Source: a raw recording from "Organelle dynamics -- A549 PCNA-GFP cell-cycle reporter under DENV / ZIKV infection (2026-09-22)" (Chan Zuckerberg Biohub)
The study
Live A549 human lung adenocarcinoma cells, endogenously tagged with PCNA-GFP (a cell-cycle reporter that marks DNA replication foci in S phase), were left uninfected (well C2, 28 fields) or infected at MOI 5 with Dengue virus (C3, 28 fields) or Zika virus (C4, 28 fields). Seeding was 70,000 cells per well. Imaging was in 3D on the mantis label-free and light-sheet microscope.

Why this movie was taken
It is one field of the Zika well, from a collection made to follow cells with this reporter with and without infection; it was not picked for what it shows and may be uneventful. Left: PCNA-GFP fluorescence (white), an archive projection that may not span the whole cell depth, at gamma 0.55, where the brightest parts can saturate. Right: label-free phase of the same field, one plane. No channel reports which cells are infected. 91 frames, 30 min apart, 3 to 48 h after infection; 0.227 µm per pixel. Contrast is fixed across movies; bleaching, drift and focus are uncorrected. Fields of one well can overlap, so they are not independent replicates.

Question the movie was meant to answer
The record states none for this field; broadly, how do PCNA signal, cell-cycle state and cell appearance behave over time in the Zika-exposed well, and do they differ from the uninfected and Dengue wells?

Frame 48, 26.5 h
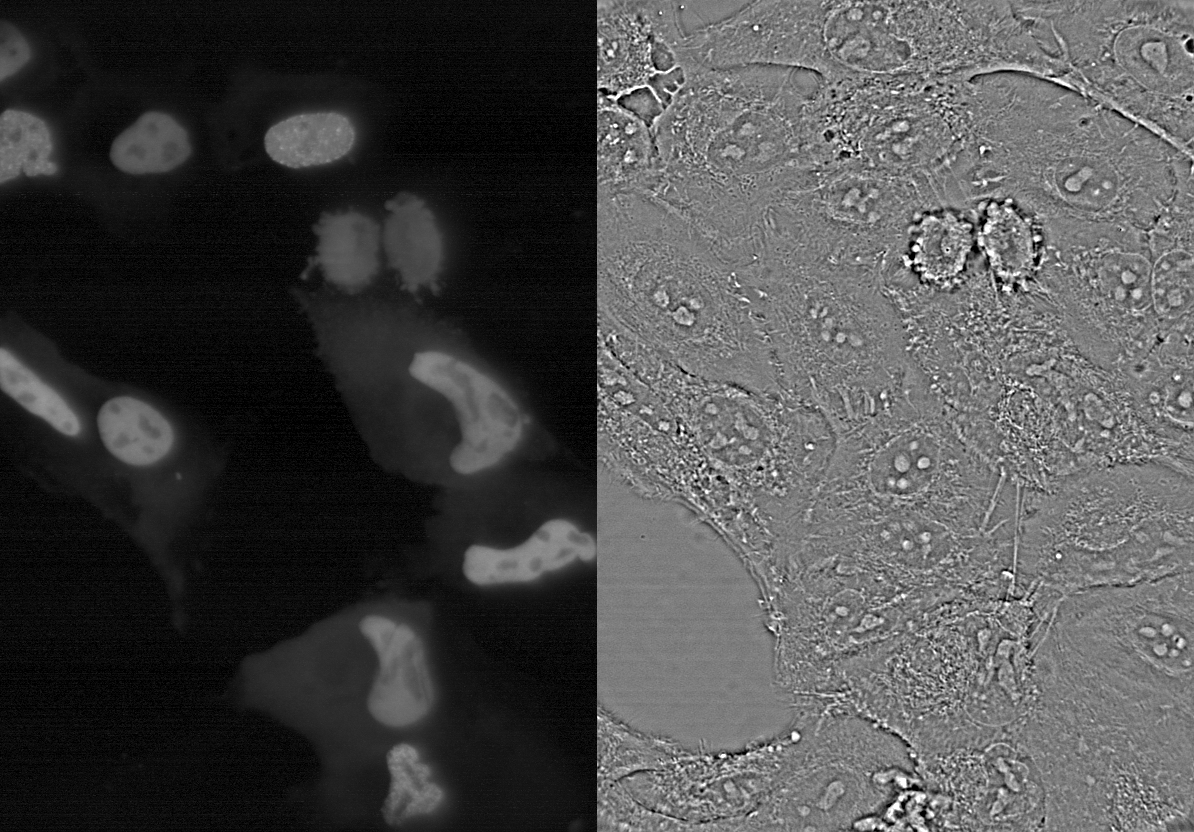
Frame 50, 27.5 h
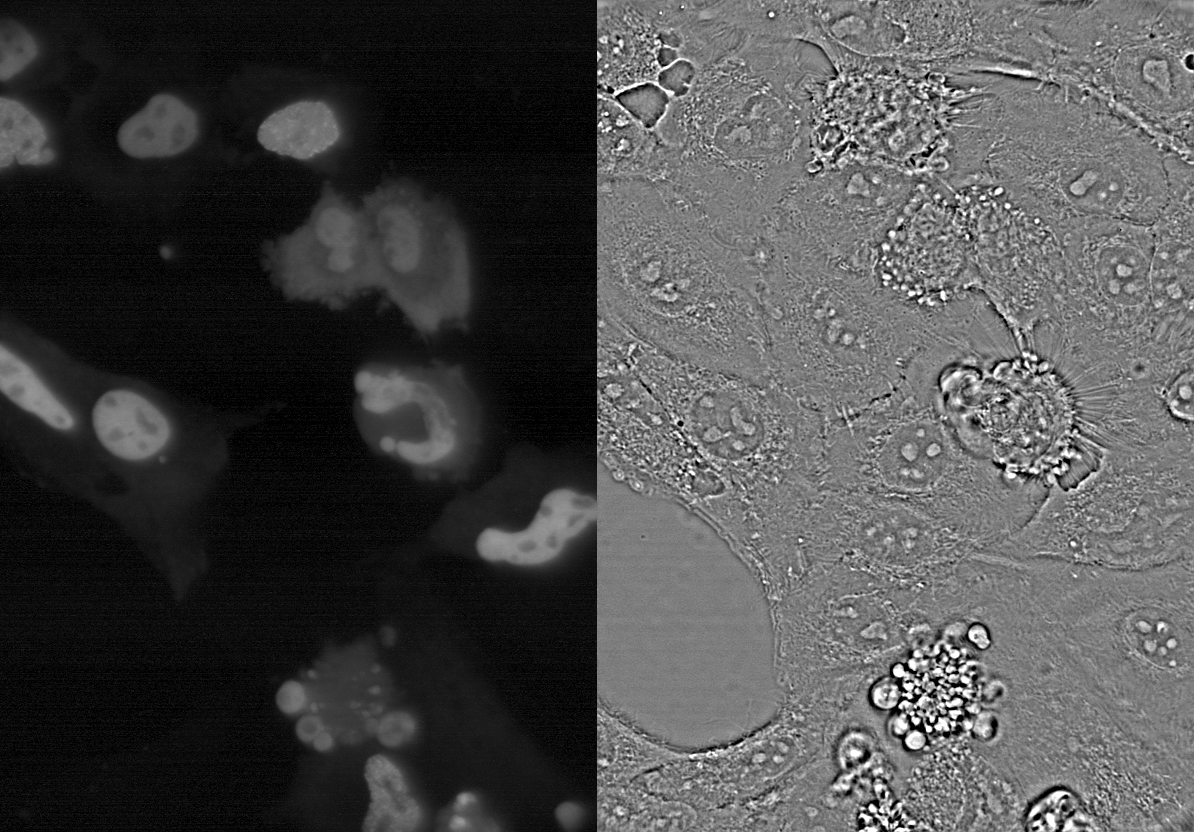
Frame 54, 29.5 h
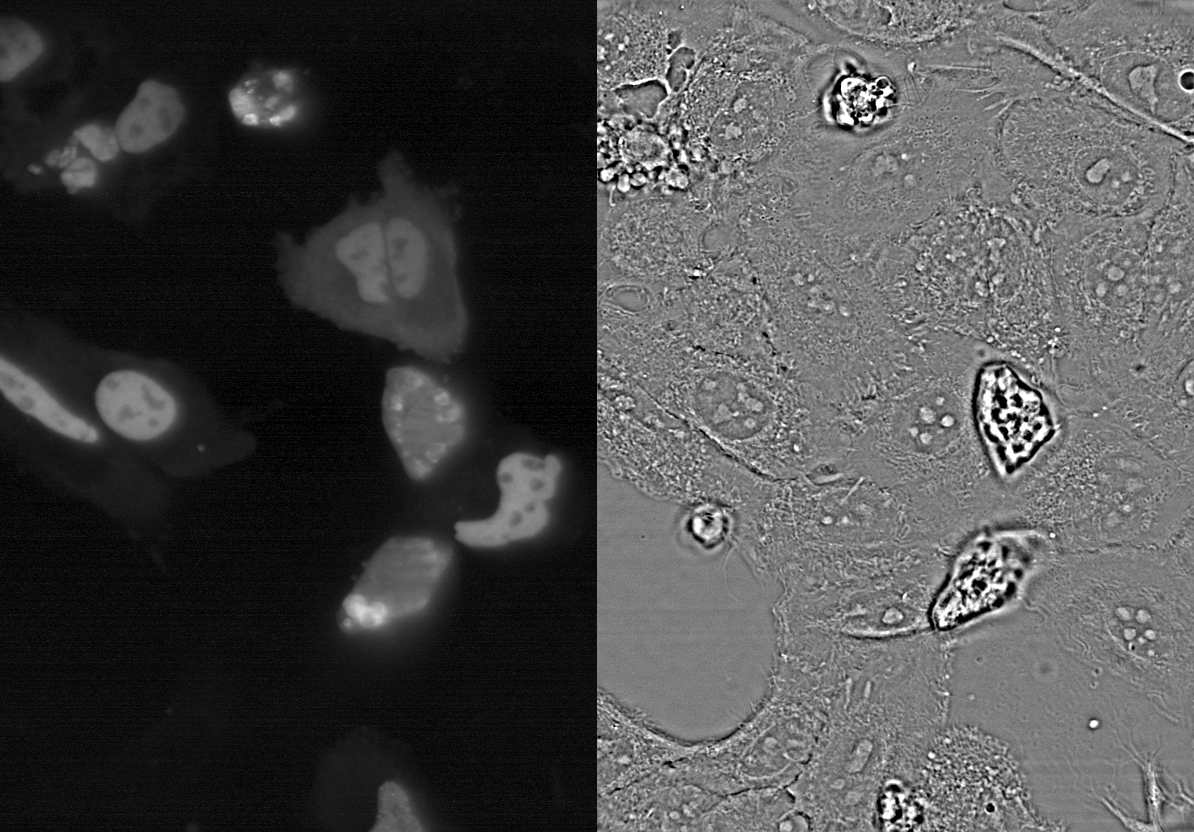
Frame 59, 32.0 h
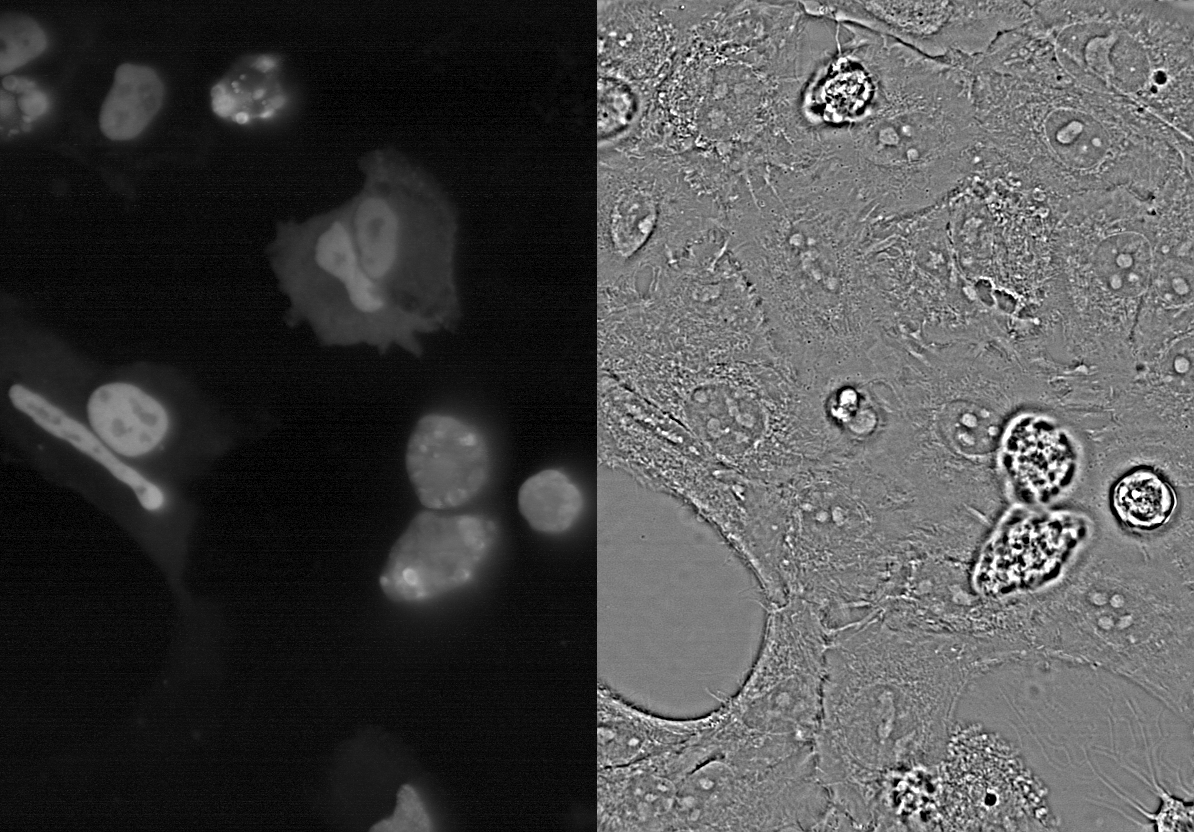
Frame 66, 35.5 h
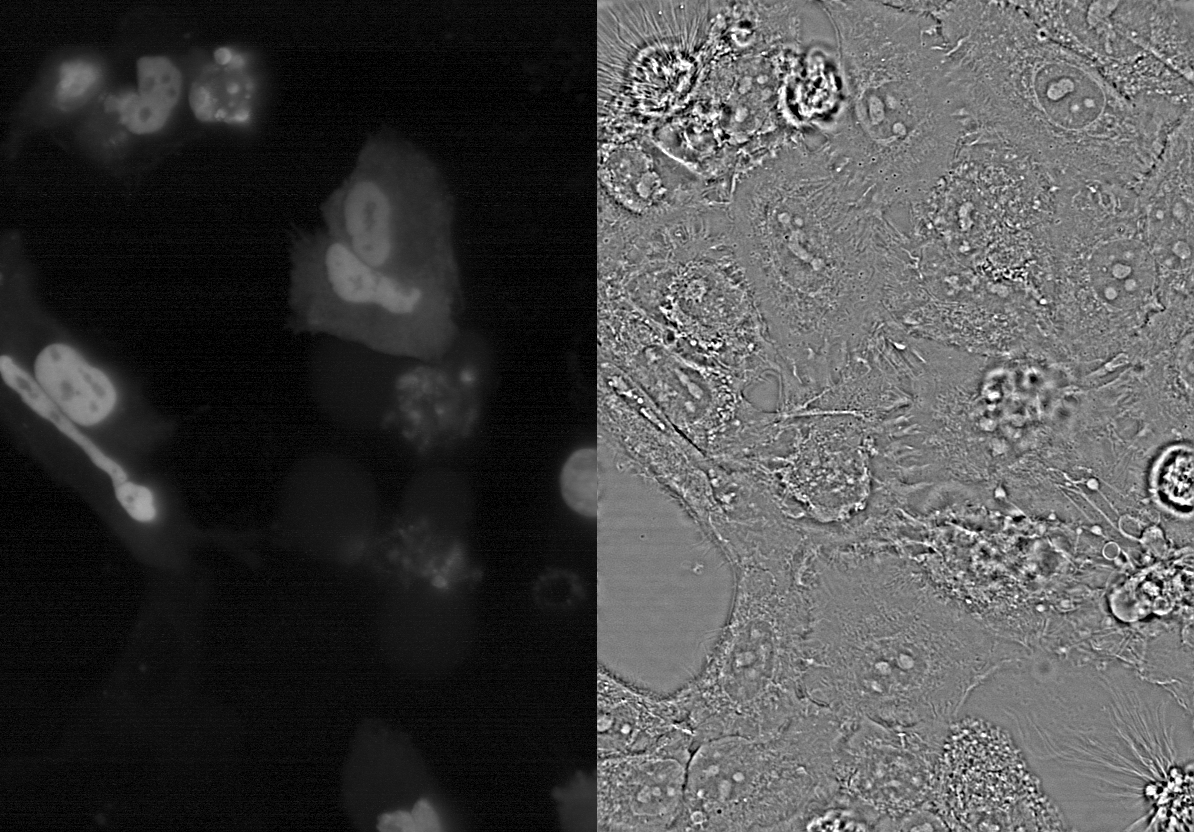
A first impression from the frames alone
Late-born daughters keep much PCNA in the cytoplasm for about 10 h. Daughters born early had a clearly dimmed cytoplasm and strong nuclear PCNA by about 5 to 7 h after division (9 to 11.5 h), and the large cell's daughters by about 5.5 h. The pair born at 26.5 h still has a bright cytoplasm and only modest nuclear enrichment at 36 h, then dies at 37.5 to 38 h. Weak import, leaky envelopes or failure to retain PCNA could explain it. Flaviviruses are known to interfere with nucleocytoplasmic transport, but applying that here is inference. Overlap of the two cells adds cytoplasmic signal, so the projection may exaggerate the effect.

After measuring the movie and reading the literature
Slow PCNA return also occurs without virus
Two cells born late in a Zika-exposed field returned PCNA to their nuclei more slowly than all six measured early-born cells there, but four of nine measured uninfected cells were slower still by two methods, so the delay is not evidence that the virus damaged nuclear import.

What could not be tested comes first: infection status, import itself and linear 3D intensity are not available, and only one late Zika pair exists here.

When a cell divides, PCNA floods the whole cell and the daughters must re-concentrate it in their new nuclei. The first reader noticed that a pair born at 26.5 h in a Zika-exposed field kept a bright cytoplasm until death about 11 h later, unlike earlier-born daughters, and suggested disturbed nuclear transport.

The description is partly right. The pair and timing are real. With gamma undone, its pooled nuclear-to-cytoplasmic ratio rises from 2.4 at 5 h to 3.5 at 9 h; measuring the nuclei separately gives 3.4 and 2.7, then 3.9 and 2.8. All six measurable early daughters of this field exceed the pair's mean by both methods. But the pair is slow, not stalled. Gamma makes enrichment look weak, and overlap and thickness in the projection can lower the ratio. The 12.5 h daughters could not be measured.

The interpretation is not supported. Of nine uninfected daughters, four, from three of five divisions and both fields, are slower than the late pair at 5 and 9 h by both methods; one is faster throughout; four depend on method or age. The late pair sits near the control median: above it by one method, and just below it at 9 h by the other. An uninfected cell born at 27 h follows a similar though slightly faster course and enters S phase normally about 11 h after birth; its sister is faster. In another Zika field a pair born at 14.5 h stays near 2-3 for over 20 h, survives, and one sister makes replication foci, so a low ratio alone does not foretell death or block S phase.

The simplest account, inferred rather than shown, is variable G1: cells near S phase accumulate nuclear PCNA quickly, and others keep a diffuse pool. The nearest paper opened, PMC5464964, reports that endogenous tagged PCNA stays low in the nucleus for 8-10 h after mitosis in uninfected cells. Zika and Dengue protease alter nucleoporins in Huh7 cells (PMC7354628), so a transport defect remains plausible but is not needed.

Evidence against my reading is kept: among late-born controls, only one of four is as slow at about 9 h by the stricter method, and eight of eight early Zika-well daughters were fast. A trend with birth time is therefore possible, but few families, selected tracks, crowding and non-independent fields prevent a conclusion. No paper accompanies the data. I score this as ordinary.

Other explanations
1. Virus-impaired import, leaky envelope or failed retention (about 7% as main cause). For: nucleoporin loss is published for Zika; this pair dies about 11 h after birth. Against: 4 of 9 uninfected daughters are slower, N/C rises with time, and nucleoli and nuclear edges stay distinct until death. Untested: no infection marker, no import reporter, no nucleoporin stain.
2. Projection, thickness and overlap (about 60% as a contributor). For: the two cells touch and overlap; hand patches at 9 h give 4.2 and 2.7 for the two sisters; methods differ by up to 1.8-fold in crowded controls. Against: cytoplasm outside the overlap is also visible.
3. Longer G1 or arrest in late-born cells from crowding, bleaching or stress (about 20% as contributor). For: no S-phase foci before death; 2 of 2 uninfected daughters born at 5 h were also faster at 5 h than the late pair by method 1 (1 of 2 by method 2), so a birth-time effect would not need virus. Against: the matched control also waited about 11 h before S phase.
4. Pre-death change. Against: the ratio rises through 9 h; the small drop to about 3.0 after that is within mask error.

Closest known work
Nearest: PMC5464964 (opened), endogenous mRuby-PCNA in RPE-1, HeLa, BJ, MCF10A and mouse cells. PCNA redistributes to the cytoplasm at nuclear envelope breakdown, and nuclear PCNA stays low for the first 8-10 h after mitosis before rising (text citing Figure 1E). Same: slow G1 build-up without virus. Differs: nuclear level, not N/C ratio; not A549. Left as new: only the spread of N/C among A549 daughters, which is descriptive and small.
PMC7354628 (opened in part): Zika and Dengue NS3 alter nucleoporins in Huh7; Zika lowered FG-nucleoporin staining by about 18%. It makes the viral reading plausible; no PCNA or daughter-cell measurement in the passages read.
PMC5364389 (not opened): inherited damage and p21 cause G1 arrest in daughters.
PMC9093132 (not opened): Zika causes mitotic catastrophe in neural progenitors.

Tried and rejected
Not possible here: linear 3D ratios, infection status, import reporter, nucleoporin stain.
First ring measurement cut nuclei or took in neighbours; replaced in a check with hulls, wider gaps and temporal medians, checked on outlines. It still merges the late pair, so method 2 was added.
Results against my reading: method 2 moves the 32 h control pair from about 1.9 to 2.5 and 3.5 at 9 h, so an earlier statement that both stay near 2 is withdrawn. Hand patches on that pair at 12.5 h gave 1.6 and 3.2, and 3.3 for a bright crowded control, although automatic values for the bright cell were 1.3-1.7; its outlines are unreliable, so it is not counted.
Excluded from the nine: the fast sister of the 27 h control (lost before 9 h), two uninfected daughters born at 5 h (neighbours spoil later masks), a cell born at 39.5 h (movie ends), two dim C_2_0112 cells, one round C_2_0046 cell and the Dengue pair. Selection was by measurability, not random; the best_explanation field gives counts with the first four restored.
Bleaching lowers both compartments and should not by itself make a ratio change.

